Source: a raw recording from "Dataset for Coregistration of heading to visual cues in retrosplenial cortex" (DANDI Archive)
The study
The authors image calcium activity in mouse retrosplenial cortex while a motor turns an air-floated circular chamber with wall cues around a head-fixed mouse, which walks with the floor. Heading relative to the cues changes while the head stays still. They ask how this region aligns the sense of heading with visual landmarks.

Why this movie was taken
It is one of many recordings, from a session in which wall cues were swapped between recordings; which cues were up and whether lights were on is not stated. Awake female mouse SKKS091 (TITL-GCaMP6s, Slc17a7-Cre). Two-photon imaging (920 nm) through a cranial window shows excitatory cell bodies and neuropil; GCaMP6s brightens when a neuron fires. One grey fluorescence panel, 2.18 µm per pixel, about 830 µm across; no scale bar or clock. The 53.7 s excerpt has 180 frames, 0.3 s apart, each averaging 3 raw frames, binned 2x2 and lightly smoothed, so brief events are blurred. Contrast is fixed; motion and bleaching are uncorrected. Chamber still 0 to 3.8 s (heading about -91 degrees), then turning at about 21 degrees/s from 3.9 s to the end; back at the starting heading at 21.1 and 38.4 s. The excerpt was not chosen for its content and may be uneventful.

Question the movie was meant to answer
Does the activity of individual neurons vary with heading or chamber rotation, and if so, how?

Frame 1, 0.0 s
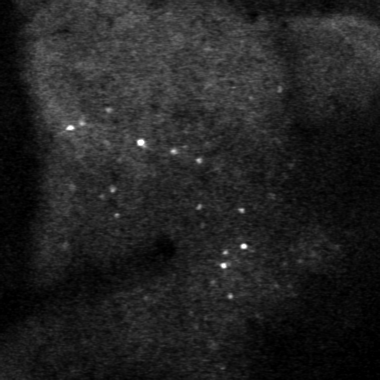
Retrosplenial cortex links where the animal is facing to the landmarks around it. Its excitatory neurons receive visual and spatial input, as well as head-direction signals from the anterior thalamus, and in other work many of them fire preferentially at particular headings or views. Here those neurons carry GCaMP6s: spikes open voltage-gated calcium channels, and the sensor brightens as calcium binds, then fades over roughly a second or more, so each signal outlasts and lags the firing behind it. Turning the chamber around the fixed head will change heading relative to the cues without normal vestibular input. A landmark-anchored cell should brighten once per turn at the same heading, whereas a cell driven by motion or arousal should follow rotation onset or walking.

At this moment the chamber is still, near -91 degrees, and activity looks sparse. Roughly a dozen and a half scattered cell bodies stand out, a few of them very strongly, over the dim neuropil of dendrites and axons; most neurons are indistinguishable from it. The bright cells have probably fired recently, but one frame cannot exclude persistently high calcium or sensor level. They show no obvious clustering by activity. The dark bands are probably shadows of overlying vessels, where silence cannot be judged.

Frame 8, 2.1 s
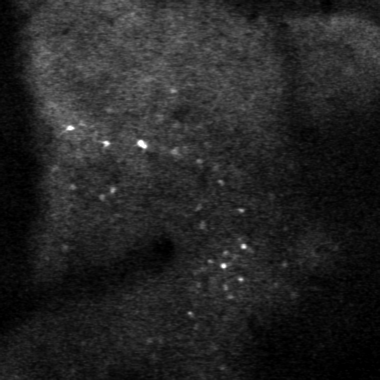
Individual retrosplenial neurons are switching in and out of activity while the chamber is still, so neither rotation nor a change of heading can explain it. One neuron in the row of bright cells begins to brighten by about 0.6 s, is strong by 1.5 s and stays bright; such a climb probably reflects a burst of spikes, with calcium outlasting it. A cell touching the brightest neuron also lights up, and several fainter ones appear elsewhere, including below the lower group. Meanwhile, two cells farther along the row fade over 1 to 2 s, as expected when firing slows and calcium is cleared.

The neuropil also brightens by about a tenth across the field from 0.9 s, so part of this may be a shared rise in network activity, perhaps with arousal or movement. The lower-group cells and the isolated neuron above them dim together, which leaves a slow focus shift possible too; the mixed directions within the row still point to separately driven cells. The drive is unseen: eye movements, small body movements or ongoing network activity are all possible. This is the baseline any heading response must exceed, by recurring at the same heading on later turns.

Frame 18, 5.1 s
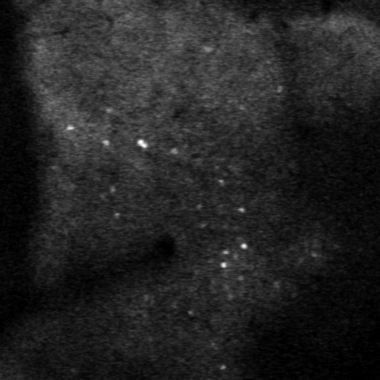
Retrosplenial activity does not surge as the chamber starts turning at 3.9 s; instead, its active set keeps changing cell by cell. By 5.1 s the cues have moved only about 25 degrees, and the touching pair in the bright row stays strong throughout. The two cells beside it decline, mainly over the last second or two, as do several weaker neurons below the row and one in the lower group, so their firing has probably slowed and calcium is being cleared. Some of this overlaps with rotation, but a cell higher up was already fading by 3.6 s, and one far below the lower group brightened between 2.7 and 3.6 s, before any movement.

A few faint cells stand out by 5.1 s, including one below the row and two in the upper tissue. They could be early responses to the moving cues or to motion, but the fine vessel pattern also sharpens, so a slight focus shift may contribute. Only recurrence on later turns can separate heading tuning from chance timing.

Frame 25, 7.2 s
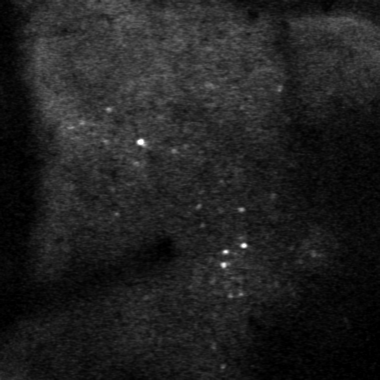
Retrosplenial neurons are now handing activity over from one to another as the cues go from about 25 to 70 degrees of rotation, while the shared signal falls: the neuropil brightening that began before rotation sinks back by about 6.3 s. Turning the chamber has therefore not raised overall activity. In the touching pair, the dimmer partner fades steadily while its neighbour stays bright. Having lit up before rotation, it has probably stopped firing, and the split shows two separately driven cells. The two row cells beside the pair fall towards neuropil level, continuing their earlier decline.

Other neurons switch on during the turn: one next to the row's end cell appears by 5.7 s, a cell in the lower group climbs progressively, and two small cells below that group emerge from about 5.7 s. These are better heading candidates, but ordinary turnover could produce them too. One faint upper cell flagged at 5.1 s has since faded, though fine vessel detail there also softens, so focus may contribute. The other two bright lower-group cells stay bright across headings, which argues against sharp heading tuning in them so far.

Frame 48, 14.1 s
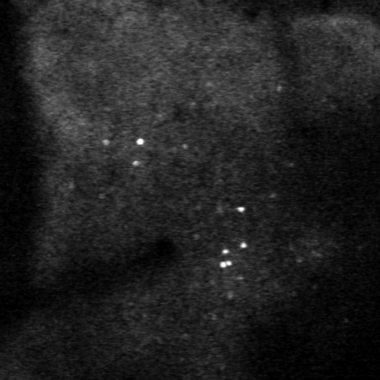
Different retrosplenial neurons become active as rotation passes from about 70 to 215 degrees, still without a shared rise. The isolated neuron above the lower group strengthens in two steps, near 80 to 90 degrees (7.8 to 8.1 s) and again near 140 degrees (10.5 to 10.8 s), then stays bright; a weak row cell re-emerges by 11.7 s. Two sharper onsets follow. A neuron touching the lowest bright cell of the lower group is strong by 12.9 s, near 190 degrees, and a cell just below the row climbs between 12.9 and 14.1 s, probably from renewed bursts of spikes. Meanwhile, an upper-left cell, one of the two small cells under the lower group and the one far below them fade into the neuropil.

These staggered onsets fit different preferred headings, but also spontaneous turnover. Heading tuning predicts that the two sharp risers recur near 30 to 31 s. The brightest row neuron stays bright across more than half a turn, so it is not sharply heading-tuned; it sits at the top of the display range, however, so smaller changes in its calcium would be hidden.

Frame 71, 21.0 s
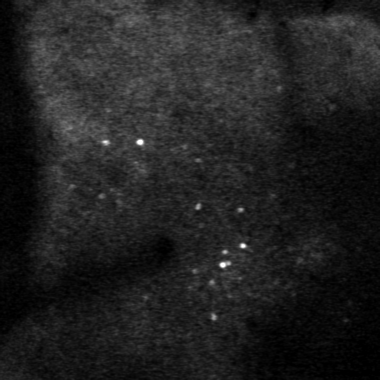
Retrosplenial activity keeps changing hands as rotation goes from about 215 degrees to nearly a full turn, and the starting heading does not bring back the starting ensemble. The partner once touching the brightest row neuron stays dark, although the heading again nears the one at which it first fired. A neuron well below the lower group appears by 19.2 s and strengthens by 21.0 s, but it lies about 110 µm from the still more distant cell that lit before rotation, which stays dark. It is a newly active neuron, not a heading-consistent repeat.

Other neurons join in sequence: one to the side of the row and one just under the lower group by 15.3 s, then one beside the isolated neuron from 17.4 s, strong by 19.2 s. The last of these starts during a modest neuropil brightening across the field at 16.8 to 17.7 s, which accompanies a small tissue shift, so movement may help to recruit it. The isolated neuron itself fades, as does the late-onset partner in the lower group.

The cell below the row dims, partly returns at 18.6 s and dims again, while a row cell beside the brightest neuron does the opposite, so focus drift may have exaggerated its earlier "sharp" rise.

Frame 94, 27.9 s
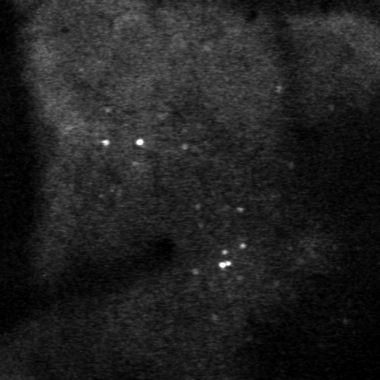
Retrosplenial neurons keep switching individually as the second turn goes from the starting heading to about 140 degrees past it, and timing relative to the first turn starts to matter. The partner touching the lowest bright cell of the lower group strengthens by about 25.5 s, near 90 degrees, and stays bright. On the first turn it was strong only near 190 degrees, so this earlier return argues against a narrow heading preference, though broad or conjunctive tuning remains possible.

The neuron well below the group peaks at 21.6 s, about 10 degrees past the starting heading, and the one beside the isolated neuron peaks at 22.2 s; both then fade over seconds, as calcium does when firing slows. Neither was active when rotation first set out from this heading, so this is not yet a heading repeat. A neuron just under the group also loses calcium signal.

The cell below the row and an upper cell brighten together around 22.2 and 25.5 s, as the row cell beside the brightest neuron dims. This repeated opposition strengthens the case for focus shifts over reciprocal firing. The brightest row neuron stays bright.

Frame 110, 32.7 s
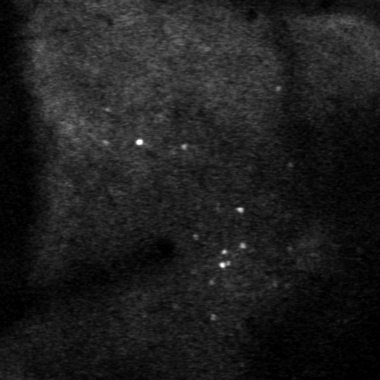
The mouse probably makes two brief movements in this stretch, and the strongest activity changes in its retrosplenial cortex cluster around them as the second turn goes from about 140 to 240 degrees. The tissue jolts by about 8 µm at 28.5 s and 6 µm at 31.5 s, each time returning within about 0.6 s. The isolated neuron above the lower group climbs across the first jolt, from 28.2 to 29.1 s near 150 to 165 degrees. It then sags and jumps again right after the second. It also rose near 140 degrees on the first turn, so heading tuning is possible, but movement-linked firing explains both of the present rises as well. The neuron well below the group, far from its earlier near-start peak, also lights up just after the first jolt. Both remain bright once the plane has returned, so this is more than displaced tissue.

The two sharp first-turn risers fail their test near 30 to 31 s: the lower-group partner fades progressively and the cell below the row shows no climb. The neuron just under the lower group brightens weakly from 31.2 to 32.4 s, near 210 to 235 degrees, close to its first-turn rise at about 225 to 255 degrees, though the second jolt falls within this rise. Another cell beside the group rises and partly fades.

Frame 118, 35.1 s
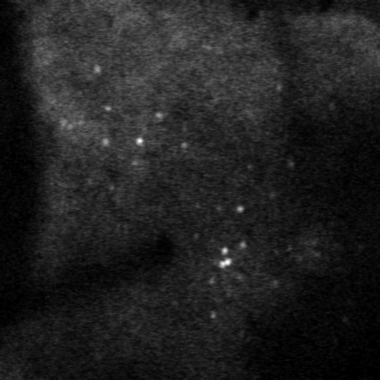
A shared rise in retrosplenial activity begins as rotation goes from roughly 240 to 290 degrees past the starting heading. The neuropil of dendrites and axons brightens across the field from 33.3 s, by nearly a tenth before 34.8 s, and several cell bodies join it. A row neuron beside the brightest one climbs from 33.6 s. By 34.8 s the partner in the lower group has regained strength, and a cell above the row, one just below it and one farther up have emerged. All this happens while the tissue is still, so it is probably real recruitment and not cells moving into focus.

The tissue then shifts by 2 to 3 µm at 35.1 s and cells look softer, so the mouse has probably begun to move. Activity that leads a movement fits arousal or movement preparation, neither of which is recorded here. The brightest row neuron dims only with that shift, so its fall need not mean less firing. A weaker field-wide rise occurred near the same heading at 16.8 to 17.7 s, so a heading contribution cannot be excluded.

The lower-group partner has now been strong near 190, 90 and 280 degrees, arguing against a stable single heading preference.

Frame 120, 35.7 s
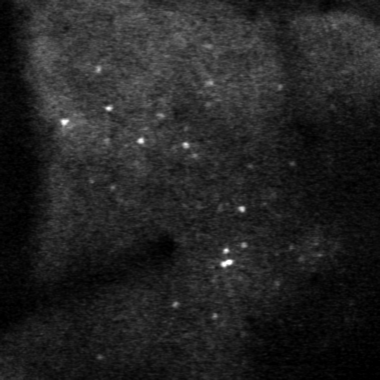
The mouse has most likely made a brisk movement that pushed its retrosplenial cortex through the imaging plane, while the shared rise in activity continues beneath the jolt. At 35.4 s the brightest row neuron almost disappears, the isolated neuron and lower group dim, and scattered other cells appear; by 35.7 s the first set is bright again. GCaMP6s cannot lose and regain its signal that fast, and the tissue shifts by about 8 µm and partly back, so this flicker is displacement.

Other changes do not reverse. A neuron touching the row's end cell, already climbing at 35.1 s, becomes one of the brightest by 35.7 s, the neuron above the row stays bright, and neuropil gains a further 8% across the field. Residual depth offset could contribute to some of this, but the field-wide gain extends what began before the jolt, so spiking recruited around the movement is the better explanation. In other recordings, whisking and walking bouts engage large groups of cortical neurons, retrosplenial ones among them [PMC11136495]. Heading advances only about 13 degrees.

The isolated neuron's apparent fade at 35.1 s was probably partly focus, since it is strong again.

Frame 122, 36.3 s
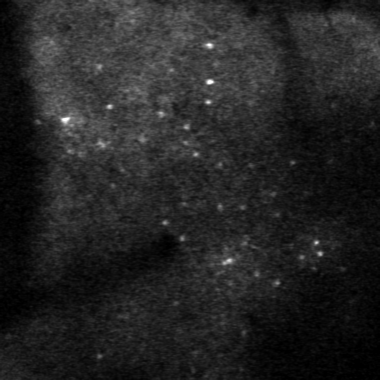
The retrosplenial tissue is sliding through the imaging plane again, more gradually than at 35.4 s, so most of this turnover is a different layer of cells coming into view. The isolated neuron drops nearly to neuropil level by 36.0 s, too fast for GCaMP6s to unbind calcium, while the lower group dims. The two strong mid-row neurons are nearly lost by 36.3 s, as the tissue shifts sideways by a few micrometres.

Meanwhile three upper neurons, a cluster to the side of the lower group and two cells beside the dark vessel shadow emerge. Some may also be firing, since the sensor can rise quickly, but the simultaneous losses favour displacement. The neuron above the row peaks at 36.0 s and then dims, as a cell at intermediate depth would.

The neuropil nevertheless stays raised, over a tenth above its level at 34.8 s, and the neuron touching the row's end cell holds its brightness through the slide. The network surge is therefore probably still running, only seen through moving tissue. Heading advances only about 13 degrees. The mouse has probably moved again or changed posture; unless the plane returns, the 38 s heading test cannot be trusted.

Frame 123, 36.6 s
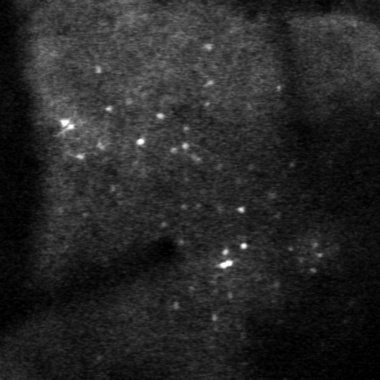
The retrosplenial tissue is sliding back toward its earlier imaging plane, so familiar neurons return together, and they return into a network that has become more active. Within 0.3 s the isolated neuron, the lower group and the stronger mid-row neuron are bright again, while the three upper cells, the cluster beside the lower group and the two cells by the vessel shadow dim. GCaMP6s can rise this quickly but cannot decay so fast, and the opposite changes come with a shift of about 5 µm, so displacement explains those best.

Not all the brightening is a return. The row's end cell, weak at 35.1 s, is now strong beside its already bright neighbour and an adjoining process, and a cell below them also lights up. Cells farther along the row that were near neuropil level at 34.8 s start to rise, and neuropil keeps gaining. These cells were not lit when the same plane was last in view, so new firing is likely. A sustained posture change now looks less likely than a transient movement.

The isolated neuron still holds high calcium near 320 degrees, so any heading preference is broad. The 38 s test may be usable if the plane settles.

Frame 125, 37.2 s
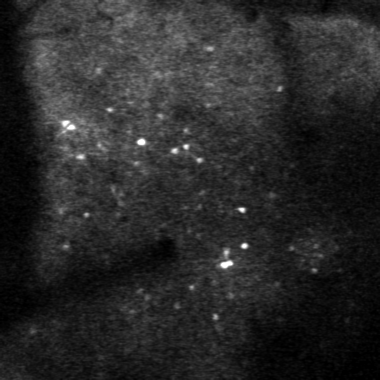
Retrosplenial cortex reaches the peak of a broad activity surge just as its tissue settles back near the earlier imaging plane. At 37.2 s neuropil is about 40% brighter than at 33.3 s, across all parts of the field, and some thirty cell bodies have brightened clearly since 34.5 s while only about two have dimmed. Vessel outlines again match those seen before the jolts and the sideways offset is only 2 to 3 µm, so displacement cannot explain such one-sided gains. An 8 µm jolt at 28.5 s left neuropil nearly unchanged. Many excitatory neurons and their inputs have therefore probably fired within a few seconds, around a probable movement; arousal is a likely driver, though nothing here records it.

The row's end cell and its neighbour are both strong, three cells farther along the row climb steeply, and cells above the vessel shadow begin to rise. Only the upper interlopers and the neuron above the row recede, as cells leaving focus would.

The isolated neuron stays bright near 335 degrees, and the neuron well below the lower group has regained about three quarters of its peak signal. In a surge this wide, neither is evidence of heading tuning.

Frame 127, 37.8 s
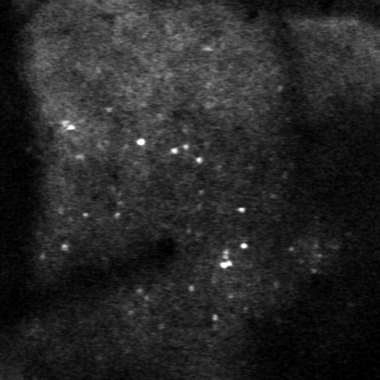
The surge in retrosplenial cortex has passed its peak: field-wide neuropil falls from 37.2 s and individual neurons separate in their timing. One body of the touching pair at the row's end dims steadily, along with the neuron just below it and one above the row. The neuron below drops by nearly half in 0.6 s, which is quick but possible for calcium clearance after a short burst, and slight residual settling could add to it. The row's end cell beside them holds its signal, so the pair are separately driven.

Meanwhile the neuron at the row's opposite end brightens, and three small cells above the vessel shadow strengthen stepwise. Rising cells mixed with falling ones, with a sideways shift of only about 2 µm, fit staggered recruitment within the surge better than a single change of focus.

Heading is now near 348 degrees. The neuron well below the lower group holds about three quarters of its peak signal, at a phase where it was also rising on the first turn. With so many cells active, that agreement carries little weight. The isolated neuron remains bright.

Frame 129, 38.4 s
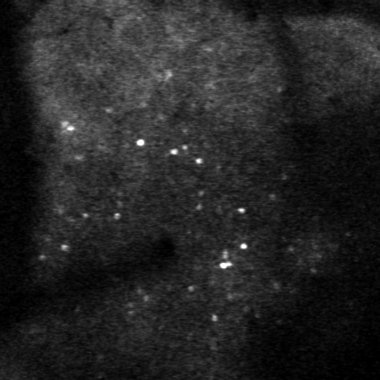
The retrosplenial surge is subsiding as the chamber completes its second turn, so the ensemble at the starting heading is shaped more by that recent event than by heading. Neuropil has lost about half of its gain within 1.2 s, as GCaMP6s would after firing slows. The strong row neurons, the isolated neuron and the lower group stay bright. With only about 2 µm of sideways drift left, the plane looks stable enough for a cautious test.

The neuron well below the lower group holds a raised signal, as it did near this heading a turn earlier, but it rose with the surge and was also active near 160 degrees, so its preference for the starting heading gains little. The isolated neuron remains bright, although it had faded by this heading a turn earlier, which weakens the consistency suggested by its rises near 140 to 160 degrees.

An upper neuron brightens stepwise over 0.6 s while another farther up dims, and the cluster beside the lower group recedes. The neuron beside the isolated one has begun to climb. These rises may be new firing, though small depth settling remains possible.

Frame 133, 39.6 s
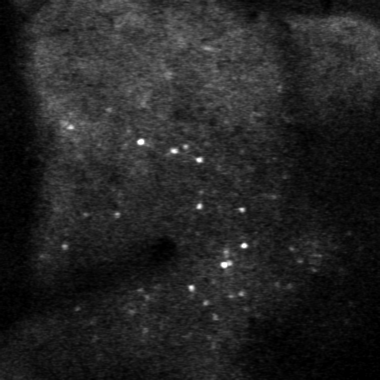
Retrosplenial neurons are separating in time as the third turn begins: many lose calcium in the tail of the surge while a few start firing. On the row-end side of the tissue, the touching pair, the cell below it and some cells near the vessel shadow dim over a second or more, at a pace that calcium clearance can explain without tilting tissue. Toward the lower group, one neuron below and beside it jumps between 39.0 and 39.3 s and stays strong, while two weaker cells nearby emerge. The plane drifts by only about 2 µm, so a small group firing together is likelier than displacement.

The neuron beside the isolated one climbs abruptly at 38.7 s and is near its maximum by 39.6 s, about 27 degrees past the start. It also peaked at about 23 degrees on the second turn, which makes it a clear two-turn repeat. However, it was also strong near 315 degrees on the first turn and stayed dim when rotation first left the starting heading, so any tuning is loose. The neuron well below the lower group fades. The strongest row neurons and the main lower-group cells stay bright.

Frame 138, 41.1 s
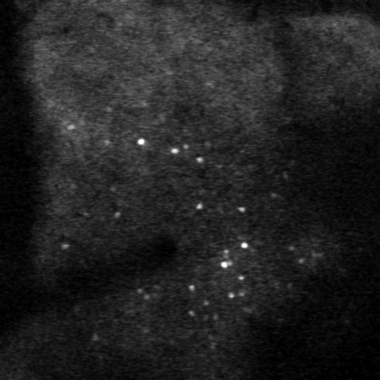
Retrosplenial neurons resume staggered, one-by-one turnover as heading moves from about 25 to 57 degrees past the start, and the field-wide neuropil signal returns almost to its usual level. With sideways drift of only about 1 µm and the strongest cells steady, firing is a better explanation here than during the earlier jolts. A neuron just below the lower group appears abruptly at 40.2 to 40.5 s and stays lit, as a nearby weaker one strengthens; another, farther below, emerges by 40.8 s. The first and third of these were last clearly bright together at about 0.6 to 4 s, mostly before the chamber moved, and are not the small cells that emerged near 40 degrees on the first turn. Their return looks like a recurring pair, not a heading response.

The neuron that jumped at 39.3 s has lost about 40% of its signal in 1.5 s, as GCaMP6s should after a burst, and its two weaker companions dim too. The row neuron nearest the lower group declines gradually, and two faint upper cells sink into the neuropil. No population-wide heading response appears.

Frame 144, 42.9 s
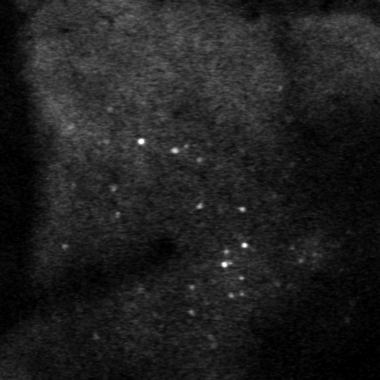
Retrosplenial neurons are mostly losing calcium signal as heading moves from about 57 to 94 degrees past the start, so the last of the cells recruited around the movement are fading, while one cell switches on. A neuron between the row and the vessel shadow emerges at 41.4 s and is clear by 41.7 to 42.0 s, dimming slightly only in the last frame. Its rise while others fade makes firing likely. It was also bright while the chamber stood still at another heading, which argues against this heading being its trigger.

The row neuron nearest the lower group continues its gradual decline, which fits slowed firing. Several cells in and below the lower group also weaken, including those lit around 40.5 s. The last step, at 42.9 s, also dims a strong mid-row cell and the row's opposite end, so a small depth change may contribute.

The lower-group partner shows no clear rise near 90 degrees, where it was strong on the second turn, further weakening a fixed preference. The isolated neuron dims modestly, so a renewed rise near 45 to 46 s would be informative.

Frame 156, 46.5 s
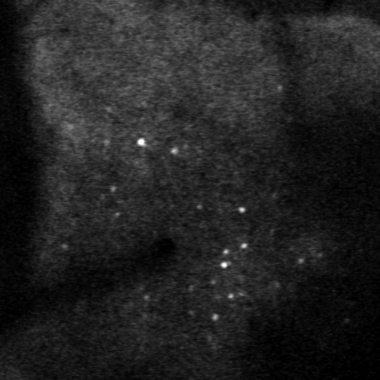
Retrosplenial neurons keep turning over one by one as heading moves from about 94 to 170 degrees past the start, and the isolated neuron gives a third, earlier rise. It strengthens between 43.5 and 44.1 s, near 110 to 120 degrees, and stays bright; its earlier rises began near 80 to 140 degrees on the first turn and near 150 on the second. It was already bright before rising, so this fits broad modulation of ongoing activity better than sharp heading tuning.

The partner touching the brightest row neuron lights again at 43.2 to 43.5 s, near 105 degrees, having first fired while the chamber was still at the starting heading. The neuron well below the lower group switches on between 44.1 and 44.7 s, near 125 degrees, probably after new spikes. Two neighbours to its side and one above it sink towards the neuropil, while a cell beside the group strengthens towards 45.6 s. The row neuron nearest the group finishes its slow decline, as calcium clearance after slowed firing would produce.

The brightest row neuron stays bright and the tissue drifts only 1 to 2 µm, so individual firing changes are plausible, although the joint losses leave some depth change possible.

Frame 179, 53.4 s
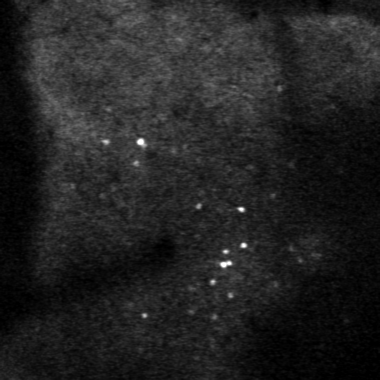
Retrosplenial neurons keep changing individually as heading moves from about 170 to 316 degrees past the start, ending in a modest shared rise. A row neuron beside the brightest one fades gradually, as slowed firing would produce. The brightest neuron's touching partner and a row cell near it strengthen together towards 50.4 s, the cell below the row climbs to about 52 s, and a neuron beyond the vessel shadow is strong by 51.0 s.

The neuron just under the lower group rises from about 48 to 50.4 s, near 205 to 250 degrees. The same cell rose near 225 to 255 degrees on the first turn and weakly near 210 to 235 on the second, so it is the best three-turn candidate for heading tuning here.

Between 49.8 and 52.5 s neuropil gains about a tenth and several cells brighten together, around two tissue shifts of about 2 µm, a weaker echo of the movement-linked surge. The isolated neuron jumps at 52.2 s, near 290 degrees, higher than near its supposed preferred heading, and the lower-group partner follows, somewhat later in heading than its second-turn rise near 275. Three turns, unrecorded movement and uncorrected focus shifts establish neither stable heading tuning nor a sustained rotation response.

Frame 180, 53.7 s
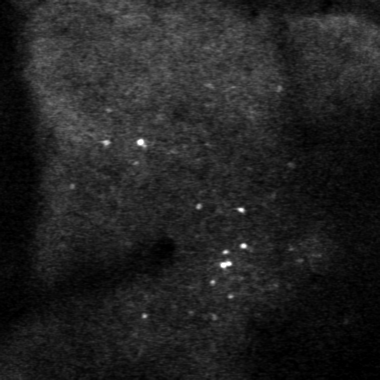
Retrosplenial activity is essentially unchanged as heading advances only about 6 degrees, to roughly 322 degrees past the start. The brightest row neuron, the isolated neuron and the main lower-group cells hold their signal. The lower-group partner also stays strong, as expected when GCaMP6s outlasts the spikes behind its recent rise.

The cell below the row dims noticeably within 0.3 s, faster than calcium clearance alone would readily explain. A faint upper structure and a small cell to the side of the row become clearer at the same time, and the tissue shifts by 1 to 2 µm. A slight depth change is therefore likelier than a firing handover, which adds to the doubt about that cell's earlier rises.

The excerpt ends before the third turn is complete, so this step adds no new test of heading. Individual neurons clearly vary, but their link to heading or rotation remains unproven here.

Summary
Retrosplenial excitatory neurons help relate heading to landmarks. GCaMP6s reports their spikes as calcium signals that outlast the firing. Activity was mostly sparse: a few neurons stayed bright while others rose and faded individually. This turnover, with a modest field-wide neuropil rise (0.9 to 2.4 s), was under way while the chamber was still. Rotation from 3.9 s brought no surge; shared signal instead fell by 6.3 s. The starting heading did not restore the starting ensemble at 21.0 s. Brief tissue jolts at 28.5 and 31.5 s, probably mouse movements, coincided with several onsets. The main event was a broad surge. Neuropil and several cells rose from 33.3 s while the tissue was still, jolts followed at 35.1 to 36.6 s, and neuropil peaked about 40% up at 37.2 s with some thirty cells recruited. It faded by about 41 s. Individual turnover then continued, with a weaker shared rise at 49.8 to 52.5 s.

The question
Partly. Individual neurons clearly vary during rotation, but neither stable heading tuning nor a rotation response is established. Neurons also switched while the chamber was still, and no shared rise followed 3.9 s. Of 49 neurons measured, only one matched across turns beyond the 5% chance level, where two or three would by luck. The neuron just under the lower group is the best candidate by eye, rising near 205 to 255 degrees past the start on all three turns (14.7 to 16.2, 31.2 to 32.4, 48 to 50.4 s), weakly on the second. The isolated neuron is weaker than it looks: its second-turn rises flank jolts, and a strong rise came near 290 degrees (52.2 s). Sparse tuning is expected, since about 12% of mouse retrosplenial units recorded elsewhere were head-direction cells [PMC10932540]. With under three turns, one direction, unrecorded movement and uncorrected focus shifts, this excerpt cannot settle it.

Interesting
1. The largest change followed probable movement, not heading or rotation onset. Neuropil gained across the field from 33.3 s, before the tissue shifted, and decayed over seconds after it settled. An 8 µm jolt at 28.5 s changed it by only about 4%, so displacement alone is a poor explanation. Smaller rises also tended to accompany tissue shifts here, though not in another recording from this mouse. Whisking and walking recruit retrosplenial neurons in other work [PMC11136495]. I am fairly confident of the surge, less so of its cause. Face and wheel video, pupil size and a calcium-independent red label would decide.

2. The brightest row neuron and the lowest bright cell of the lower group are bright from 0.0 to 53.7 s apart from the jolts. They may fire tonically, or have high resting calcium or sensor levels. Both sit at the display ceiling, so modulation could be hidden. Unclipped raw data, plus a check for sensor-filled nuclei, would tell.

3. The lower-group partner was strong near 90 and 280 degrees on turn two, and about 300 degrees on turn three. Two-peaked tuning, reported for some retrosplenial neurons in rats in two-fold symmetric spaces [PMC9761682], is a low-confidence guess. Its 190-degree first-turn rise and missing third-turn 90-degree rise argue against it. Many motion-corrected turns in both directions, with cues rotated, would test it.

